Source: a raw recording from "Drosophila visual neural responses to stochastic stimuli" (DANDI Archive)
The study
The authors alter ion channel expression in single cell types of the fly motion-detection circuit and ask how the timing of excitatory and inhibitory inputs sets the speed tuning of direction-selective T4 and T5 cells.

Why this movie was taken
It is one of many recordings of visual neurons; this one is a control female (Mi1_GC6f_Axons, no manipulation listed), alongside flies with slowpoke or NaChBac in Mi1. Living Drosophila, optic lobe, two-photon imaging (930 nm) of axons of Mi1, an excitatory medulla input to T4. One greyscale panel: GCaMP6f, brighter when calcium rises. The session used visual stimuli, but what was shown during this clip, and when, is not stored. 195 frames, about 0.31 s apart (0 to 59.69 s), each averaging 4 raw frames, so faster changes are blurred; times assume 13 Hz (the series header says 3 Hz, taken as an error). Stored frames appear already motion-corrected; 383 raw frames were shifted back, so black margins and jumps can be artefacts. Horizontal stripes or uniform flicker are probably stray stimulus light. 1 px smoothing, fixed contrast, no bleaching correction; scale not recorded, orientation may be rotated or mirrored. The clip was not chosen for its content and may be uneventful.

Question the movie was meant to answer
How does calcium in unmanipulated Mi1 axons vary over time during a visual-stimulus session, if at all, and where in the field?

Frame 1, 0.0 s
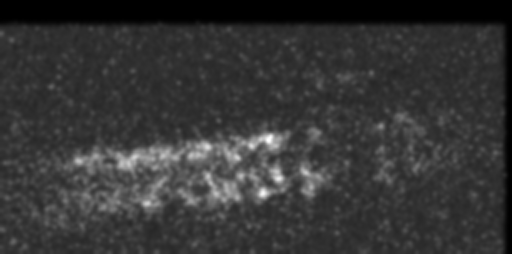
Mi1 neurons repeat once per column across the fly's medulla, so each terminal carries the signal from one small patch of visual space. From other work, photoreceptor signals reach Mi1 largely through L1, and Mi1 calcium rises when its patch brightens. That sign flip needs the glutamate-gated chloride channel GluClα, with GABAergic inhibition through Rdl also contributing, especially to the sustained part of the response (PMC6845231). Mi1's axon then releases acetylcholine onto T4 dendrites in layer M10, where the timing of this excitation relative to inhibitory inputs helps set T4's direction tuning and, as the study asks, perhaps its speed tuning. Slowpoke (a calcium-activated potassium channel) and NaChBac (a bacterial sodium channel) are used in other flies to alter Mi1's electrical response. This control shows unaltered terminals, with GCaMP6f reporting axonal calcium, a proxy for depolarisation and release.

Here the neighbouring arbors line up in two roughly parallel bands, a fairly continuous one and a clumpier one, bridged by fainter processes. These are probably strata of the deep medulla terminals, around M9 and M10, though the layers cannot be assigned from this frame. Dimmer, sparse arbors lie beyond a gap at one end. The brightest clumps are probably boutons, but reporter amount, focus and photon noise also affect brightness. One frame therefore gives only a baseline, and cannot show whether any column is responding.

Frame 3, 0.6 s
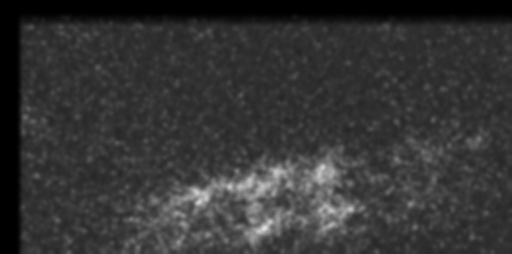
The Mi1 terminals themselves have been displaced, so this interval probably says more about brain movement than about calcium. The whole array lies deeper in the field and tilts more steeply. The far columns have faded or left the imaged area, while the paired bands and the gap before the sparse arbors are still recognisable. At 0.3 s the space between the bands fills in and their edges blur, as expected if tissue moved while raw frames were being averaged.

In living flies, head and proboscis muscles, gut movements and haemolymph pulsation can push the brain about on this timescale, though none is visible here. Part of the sideways jump follows the frame margin and so comes from registration, but the tilt and downward shift do not. A tilt or focus change would bring different boutons into the optical section, so brightening at individual clumps cannot be read as depolarisation. A genuine calcium change could be hidden underneath, but no column shows one that can be separated from the movement.

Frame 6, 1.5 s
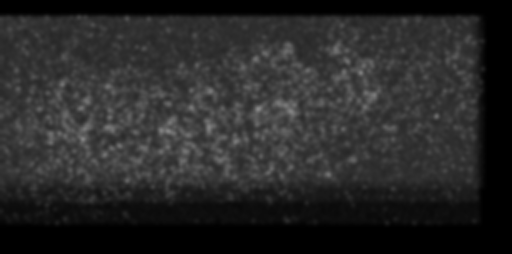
Mi1 terminals in two neighbouring clusters, perhaps adjacent columns, flare at 0.9 s in both bands, while arbors on either side stay dim. A depolarisation shared along each axon would raise calcium in both strata together, so a brief, local response is possible. However, these clusters were already among the brightest at 0.6 s, and they sharpen as they brighten. Steadier tissue or a better focal plane could therefore concentrate the same fluorescence into fewer pixels, and I cannot separate the two.

By 1.2 s only scattered boutons stand out, and by 1.5 s the bands dissolve into faint, widely spread arbors. GCaMP6f could lose much of a small transient in a few hundred milliseconds, but falling calcium would dim boutons in place, not scatter them. The stepped margins show that raw frames with different shifts were averaged, so brain movement or failed registration probably explains most of this loss. It should not be read as Mi1 falling silent.

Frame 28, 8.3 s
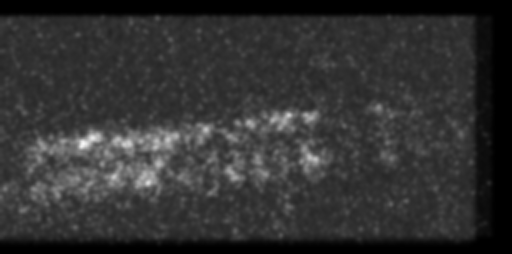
The Mi1 terminals come back as two bands by 2.8 s, with the gap before the sparse columns intact, so the collapse at 1.5 s was indeed movement rather than loss of calcium. The brain evidently does not settle: from 4.3 to 5.8 s the array is again smeared and displaced, then it re-forms and drifts back steadily.

Between these disturbances, the balance among columns changes. At 3.7 s a short run of boutons in one band outshines its neighbours. At 6.5 s several separated columns brighten in both bands: those farthest from the gap, a group beside the gap, and the column just beyond it. They then part company. The column beyond the gap falls in both bands and is faint by 7.7 s, after little more than a second, while the group beside the gap holds until 7.1 s and the far-end upper boutons stay bright to 8.3 s. Simple blur explains such staggered fading poorly, so local calcium changes, perhaps from differing light across visual space, are plausible. However, the array is still drifting and the arbor shapes change, so a tilt exposing different boutons remains possible.

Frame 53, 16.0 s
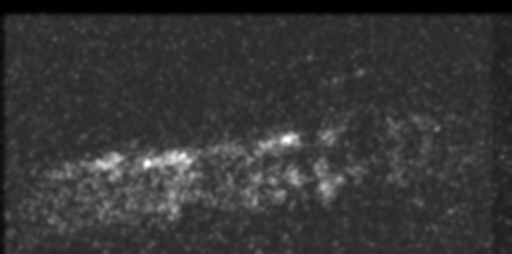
Single Mi1 columns now give the clearest hint so far of separate calcium signals, because after the smear and jump at 8.6 s the array holds its place from 8.9 s onward. Beside the gap, one column brightens in its upper boutons and lower arbor together at 9.8 s, fades by 10.8 s and brightens in both again at 11.1 s, while most of the row does not. A shared rise along the axon would do this, and repeated rises within two seconds suggest repeated input.

Beyond the gap, arching arbors are faint at 12.3 s, bright through both bands at 13.5 s and dim again by 14.5 s, with their shape largely kept. At the far end, an upper-band bouton pair peaks at 13.5 s and again at 14.8 s, with little from the band beneath, so focus shifts remain possible there. By 16.0 s a neighbouring run and the column beside the gap brighten, both with their lower arbors. Columns viewing different patches of space could peak at different times, probably following local light, but no orderly sweep is visible.

Some frames, such as 14.5 s, dim everywhere with softer arbors, so small focus changes still modulate the whole row.

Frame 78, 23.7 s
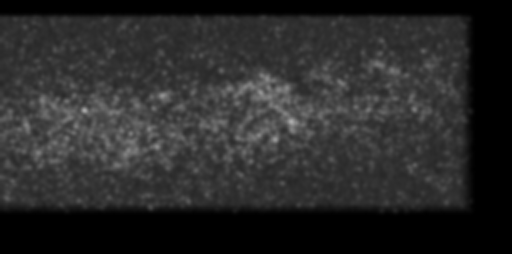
One Mi1 column, or a tight group of them, probably undergoes a real and sustained calcium rise, the strongest case so far. Already slightly brighter than its neighbours from 16.0 s, it jumps in both bands between 18.5 and 19.1 s. Its upper boutons, lower arbor and the slanting process joining them then stay bright together until 23.1 s, more than four seconds. Depolarisation spreading along one axon would raise calcium in both strata like this.

The array holds its place throughout, and the row as a whole gains little, so movement or a general gain in focus explains this poorly. Neighbouring columns stay much dimmer. The far-end cluster that was bright at 17.2 s fades to about a third by 20.3 s, which could mean its own input ended or that lateral inhibition held it down, though neither is shown.

GCaMP6f would normally decay within about a second, so the input was probably sustained or repeated. In other work, Mi1 terminals in M9/10 answer a 5 s flash with a peak that settles within 2 s to a plateau (PMC6845231), so prolonged local light could do this. The true peak may be higher, because the brightest boutons reach the display limit.

At 23.4 s both bands begin to dim or blur, and at 23.7 s the arbors scatter amid a large registration shift, which hides the ending.

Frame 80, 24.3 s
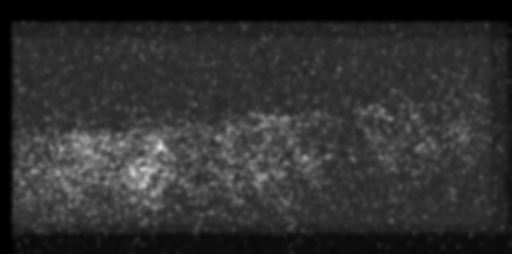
The Mi1 array is moving again, but its brightness becomes uneven along the row: by 24.3 s the columns farthest from the gap outshine those beside it, and one compact cluster there is brightest, most of all in its lower arbor. Measured along the row from the gap, this cluster lies where the column bright from 19 to 23 s lay. It is therefore probably the same axon, still loaded with calcium or driven again, rather than a new responder.

The evidence is weaker than for the sustained rise. At 24.0 s the far-end boutons already look brighter, but the arbors are smeared and the gap is almost filled in. The whole array then sits differently, and its shift varies from place to place. A tilt bringing the far end into focus could produce the same gradient without any calcium change. Because the cluster is much dimmer than at 22.5 s while the whole row is blurred, decay and loss of focus cannot be separated. The return of the gap shows the array is intact.

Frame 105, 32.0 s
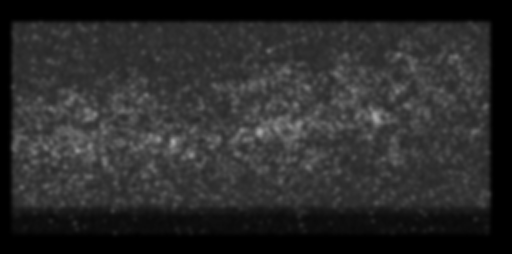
The Mi1 column that responded from 19 to 23 s probably still carries, or regains, raised calcium. At 24.6 s its slanting process and lower arbor are sharp and bright in the same place. They vanish from 24.9 to 25.8 s as the array shifts, when a column beyond the gap stands out in both bands, and return by 26.2 s. With the layout then steady, this column is bright in both bands to 28.0 s and wanes gradually, its lower arbor first.

A second column, beside the gap, behaves differently. It more than doubles in both bands within one frame at 26.8 s, stays bright for nearly two seconds, then halves in both between 28.6 and 28.9 s. The array keeps its position and sharpness across both steps, so a local calcium rise and fall fits well, with an abrupt end to local input. Columns between and around these two also gain somewhat, while arbors beyond the gap do not, so part of the drive or a slight focus gain is shared along this stretch of the row. Far-end upper-band boutons stay fairly bright after the fall.

The softer bands at 30.8 and 31.1 s and the scattered, displaced arbors at 32.0 s mark renewed movement, not proven silence across Mi1.

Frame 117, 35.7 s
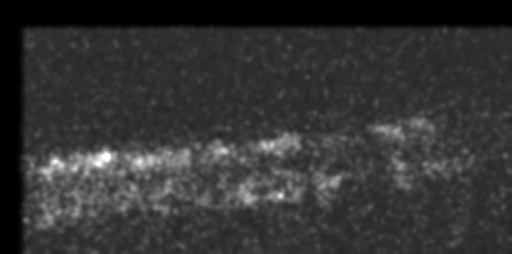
The brain's movement, probably including depth changes, dominates this interval, bringing different parts of the Mi1 array into the optical section. The two bands re-form softly by 32.6 s. At 33.2 and 33.8 s the central columns instead appear as separate, slanting arbors, a thin neurite shows beneath them and the far end turns diffuse. Calcium cannot rearrange arbors, so their brightness there is not evidence of depolarisation.

By 34.5 s the bands are sharp again, so the terminals are intact. The columns beside the gap are then bright in both bands, but dimmer in both by 35.7 s, while far-end upper-band boutons become brightest. Because focus looks similar at these two times, a local calcium fall beside the gap is plausible, with 1.2 s being ample for GCaMP6f decay. The far-end rise is weaker evidence, since the lower band there does not clearly join in. The smear at 35.1 s hides the transition, so a slight tilt remains a real alternative.

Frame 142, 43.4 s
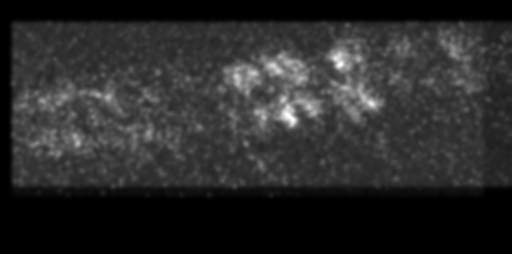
Calcium probably rises across much of the Mi1 row, most strongly at the far end. From 35.7 s the far-end upper boutons and the arbor beneath them climb together to a peak at 36.6 to 36.9 s. The column that responded at 19 to 23 s rises in both bands at the same time, as do, more modestly, the arbors beside the gap. This strengthens the far-end rise I called weak at 35.7 s, since depolarisation along each axon should load both strata. Light covering many patches of space could do this. The array keeps its position meanwhile and its sharpness changes little, though a small depth shift could still brighten a whole stretch; arbors beyond the gap dim instead.

The fall begins before any movement: by 37.5 s the far end has lost about a third and the columns nearer the gap have returned to their starting level, consistent with GCaMP6f decay. At 37.8 s the array drops, nearly vanishes and then drifts slowly back, so the faint far end at 38.2 s says nothing about calcium. Upper-band peaks from 39.4 to 41.5 s have weaker lower partners, but at 42.8 s the far end brightens in both.

At 43.1 s the row smears, and by 43.4 s the central terminals become separate bright clumps in both bands amid a large registration shift. As at 33.2 s, this rearrangement points mainly to a new depth or tilt; added calcium cannot be excluded.

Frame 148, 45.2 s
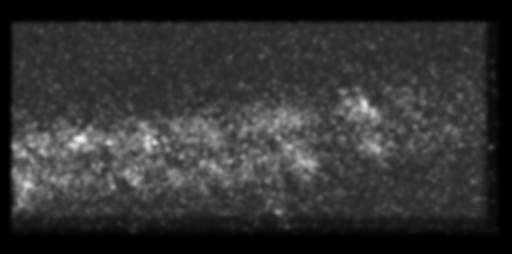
Two neighbouring Mi1 columns, or tight groups, beside the gap probably undergo a brief calcium rise, while movement limits how much of it can be followed. Bright at 43.4 s, the first dims by 43.7 s, then climbs from 44.0 s to about twice that level in both bands at 44.6 s. Its neighbour toward the gap follows, roughly doubling in both bands by 44.9 s. At that time a slanting process joins the first column's upper and lower arbors. A rise over about 0.6 s suits GCaMP6f, and depolarisation along each axon would load both strata. Far-end terminals stay dim and columns farther beyond gain less, so this is not a uniform brightening. The arbors also sharpen, however, so refocusing could contribute.

The separate-clump layout lasts from 43.4 to 44.9 s, which supports the earlier reading of a changed depth or tilt. By 45.2 s the array has dropped, the central terminals blur and the far-end bands reappear, so their brightening and the central loss cannot be read as calcium changes.

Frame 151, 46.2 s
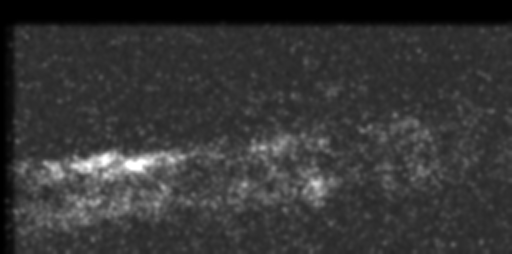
The Mi1 terminals return to a sharper two-band layout, and the far-end upper boutons become the brightest, but this is weak evidence for a calcium rise. Those boutons brighten modestly at 45.5 s and strongly by 45.8 s, just as the bands narrow and the array settles lower. They stay bright at 46.2 s, while the lower arbors beneath remain diffuse and much dimmer. Depolarisation along one axon should load both strata, so better focus on the upper boutons probably contributes much of the gain. A calcium rise mainly in that stratum cannot be excluded.

Beyond the gap, the arbor pair that was bright at 45.2 s fades, the upper part by 45.5 s and the lower more gradually. The fading continues while other terminals sharpen, so general blur cannot explain it. GCaMP6f decay would fit this timescale, but so would tilt, especially as the gap-side terminals also soften at 46.2 s.

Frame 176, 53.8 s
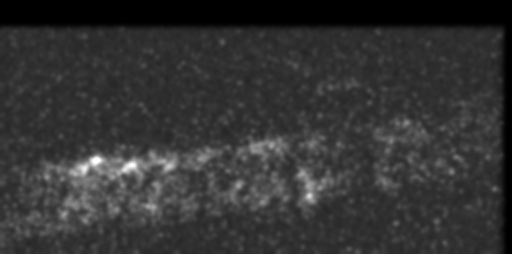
The far-end Mi1 columns probably lose calcium and later regain it, more than once. Their upper-band boutons dim from 46.2 to 47.4 s while the gap-side lower arbor sharpens and brightens, so general blur cannot explain the fall. They brighten again at 47.7 and 48.0 s, then fade by 48.3 s, which fits GCaMP6f following renewed input, although a tilt could trade focus between the two ends. The isolated faint clumps at 49.8 s again mark displacement.

At 51.4 s the array is back but its far end is faint. One far-end bouton cluster doubles in a single frame at 52.0 s, with a smaller gain beside the gap, and has partly decayed by 52.6 s. At 52.9 s it rises again, now joined by its neighbour and by the column that responded at 19 to 23 s. All three grow in both bands to a peak at 53.5 s, and all have dropped by 53.8 s. The layout largely holds through this, so depolarisations first in one column and then across several, perhaps as light changed in their patches, are plausible. The order does not establish a sweep, and slight focus changes may contribute. The gap-side lower arbor regains its branched shape, showing the terminals survived the movement.

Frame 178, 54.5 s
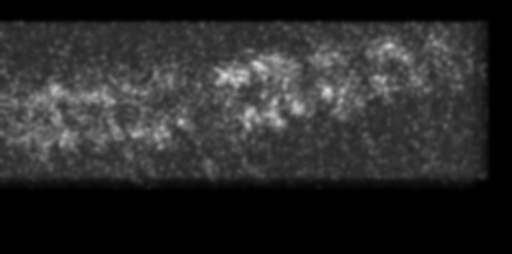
Brain movement again changes which parts of the Mi1 array are imaged, so this interval cannot show how far the far-end calcium, already falling at 53.8 s, went on to fall. At 54.2 s both bands dissolve into a diffuse haze and the two far-end bouton clusters are lost. Terminals in every column blur together, as expected if displaced raw frames were averaged. Falling calcium would instead dim boutons in place.

By 54.5 s the arbors are distinct again but rearranged. The central columns form separate clumps bright in both bands, a new dim break divides them from the far end, and an arching arbor shows beyond them. This resembles the layouts at 33.2 and 43.4 s, suggesting that the tissue repeatedly moves to a similar depth or tilt.

The far-end terminals are now moderate and similar in both bands. GCaMP6f could have partly decayed in 0.7 s, but different boutons may be in focus. Likewise, the central brightness is not evidence of depolarisation.

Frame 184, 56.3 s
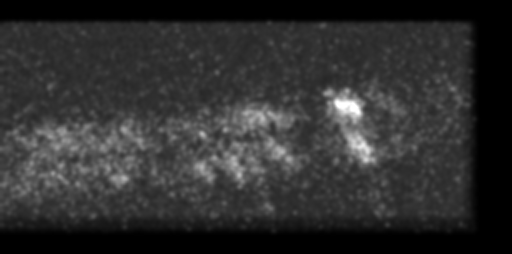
One Mi1 column, or a tight group beyond the central arbors, probably undergoes a strong calcium rise, comparable to the best earlier case at 19 to 23 s. It flares in both bands at 55.1 s, falls by half at 55.4 s, then brightens again to a peak near 56.0 s, with upper and lower arbors rising together as expected for depolarisation spreading along one axon. Input may therefore have come in repeated bouts. The central arbors beside it brighten, dip and brighten in the same frames, their lower band following more weakly, so the drive, or a change of focus, is partly shared. At the 55.4 s dip a far-end cluster brightens in both bands instead, which a tilt could also do.

By 56.3 s the array has sunk and most columns are faint and soft, yet a narrow column in about the same place stays bright through both bands and the process joining them. A general gain in focus cannot explain such selectivity; recent local input, perhaps brightening in its patch of visual space, is plausible. However, the column's shape has changed, so tilt may favour it, or an immediate neighbour may have taken its place. The central fading likewise mixes possible GCaMP6f decay with movement.

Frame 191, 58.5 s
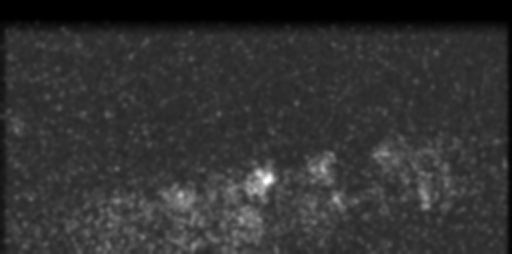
The Mi1 column just beyond the gap probably sustains its calcium rise, then loses it. As the array returns to focus by 56.6 s, this column stays bright in both bands, making a brief focusing artefact at 56.3 s less likely. Its upper boutons and lower arbor remain strong through 57.2 s, though changing outlines prevent certain identification of a single axon.

Between 57.2 and 57.8 s it falls by about half in both bands with its layout largely kept, while far-end upper boutons remain sharp and bright. GCaMP6f could decay this much in 0.6 s once local input ended. Lower arbors nearer the gap dim too, however, so either several columns lost calcium or a tilt favoured the far-end upper stratum.

The whole array softens at 58.2 s, then drops and breaks into clumps at 58.5 s. Movement again dominates, so the brightest central bouton there, with only a faint lower partner, is weak evidence of a new depolarisation.

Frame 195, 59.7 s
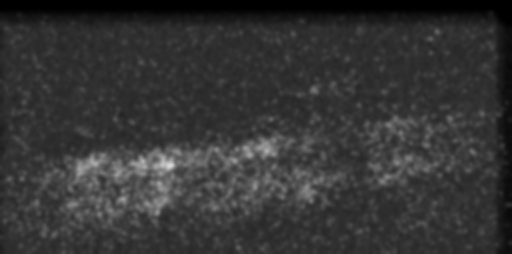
One central Mi1 column may lose calcium while its neighbour toward the gap gains a little. From 58.5 to 58.8 s the separate-clump layout largely holds, yet the central bouton dims sharply and the neighbouring upper bouton becomes brightest. The faint lower arbor beneath the central bouton dims too. Such a fall in 0.3 s is fast but possible for GCaMP6f. The neighbour's lower arbor does not clearly brighten, so a small depth change could have caused the exchange.

The array then sinks and nearly vanishes at 59.1 s, and re-forms as two soft bands by 59.7 s, so the terminals are intact and movement explains most of that loss. Upper boutons on the far side of the row are brightest at the end. The column that responded from 19 to 23 s again shows a modestly brighter lower arbor and linking process, as a shared depolarisation would give, but returning focus explains this equally well.

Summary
Mi1 terminals repeat once per medulla column. From other work, each depolarises when its patch of visual space brightens and excites T4 dendrites in M10. Here, GCaMP6f shows the terminals as two bands, probably deep medulla strata, with sparser columns beyond a gap.

Two processes overlap. First, the brain moves repeatedly, smearing, displacing or rearranging the arbors (1.5, 4.9, 23.7, 32.0, 37.8, 43.4, 49.8, 54.2 and 59.1 s). The bands re-form each time, so the terminals survive and these losses are not silence. Second, in the steady stretches between, columns probably have their own calcium rises, in both bands together. The strongest is one column at 18.8 to 23.1 s, bright for over four seconds while its neighbours stay dim, and still or again bright at 24.6 and 26.2 to 28.0 s. A column beside the gap switches up within one frame at 26.8 s and down at 28.9 s. Others are just beyond the gap (56.3 to 57.2 s, gone by 57.8 s) and, in displaced layouts, beside the gap (44.3 to 44.9 s) and beyond the central arbors (55.1 to 56.0 s). At 36.0 to 37.2 and 52.9 to 53.5 s, many columns rise together, led by the far end. Local light could drive these, but tilt or focus may contribute throughout.

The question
The movie answers this partly. Calcium in control Mi1 axons probably varies, over roughly half a second to more than four seconds, in different columns at different times. The best evidence is at 18.8 to 23.1 s, when the array holds still, and at 26.8 to 28.9 s, with support at 56.3 to 57.8 s. From 8.9 to 23.4 s the two bands of a column fluctuate together (correlation about 0.7 to 0.95), while columns more than one or two apart within the main row do not. Rises shared along most of that row also occur, near 36.6 and 53.5 s, but spare the arbors beyond the gap at 36.6 s, and none shows an orderly sweep. In another unmanipulated fly of this dataset, whose tissue keeps its layout well, most columns brighten together for a few seconds near 22, 32 and 54 s, and single columns also stand out, so both patterns appear in controls. Movement and display saturation prevent reliable amplitudes, decay times or tracking of single axons throughout. Without stimulus times, the movie cannot link these signals to vision or show what slowpoke or NaChBac changes.

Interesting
1. Upper-band boutons sometimes gain far more than the arbor beneath (13.5, 46.2 s). Mi1 calcium might be partly compartmentalised by stratum, through local calcium channels or synaptic input. Confidence is low: in steady stretches, and in the other control, the bands mostly rise and fall together, and a tilt favouring one band would look the same. Volumetric imaging with a calcium-insensitive red reporter in the same axons would test this.

2. One rise far outlasts a brief GCaMP6f transient (18.8 to 23.1 s). It resembles the peak and plateau that Mi1 terminals show to 5 s flashes in other work (PMC6845231), but could also reflect repeated input or slow calcium clearance. Confidence is good that the brightness persists, low about its cause. Voltage imaging with logged single-column flashes and darkness would separate these.

3. Similar separate-clump layouts recur at 33.2, 43.4 and 54.5 s, suggesting that the brain revisits a similar depth or tilt, perhaps through muscle or gut movements. Confidence is moderate for recurrence, low for cause; the times do not establish a rhythm. Filming the proboscis and abdomen during imaging, then immobilising muscles, would test this.

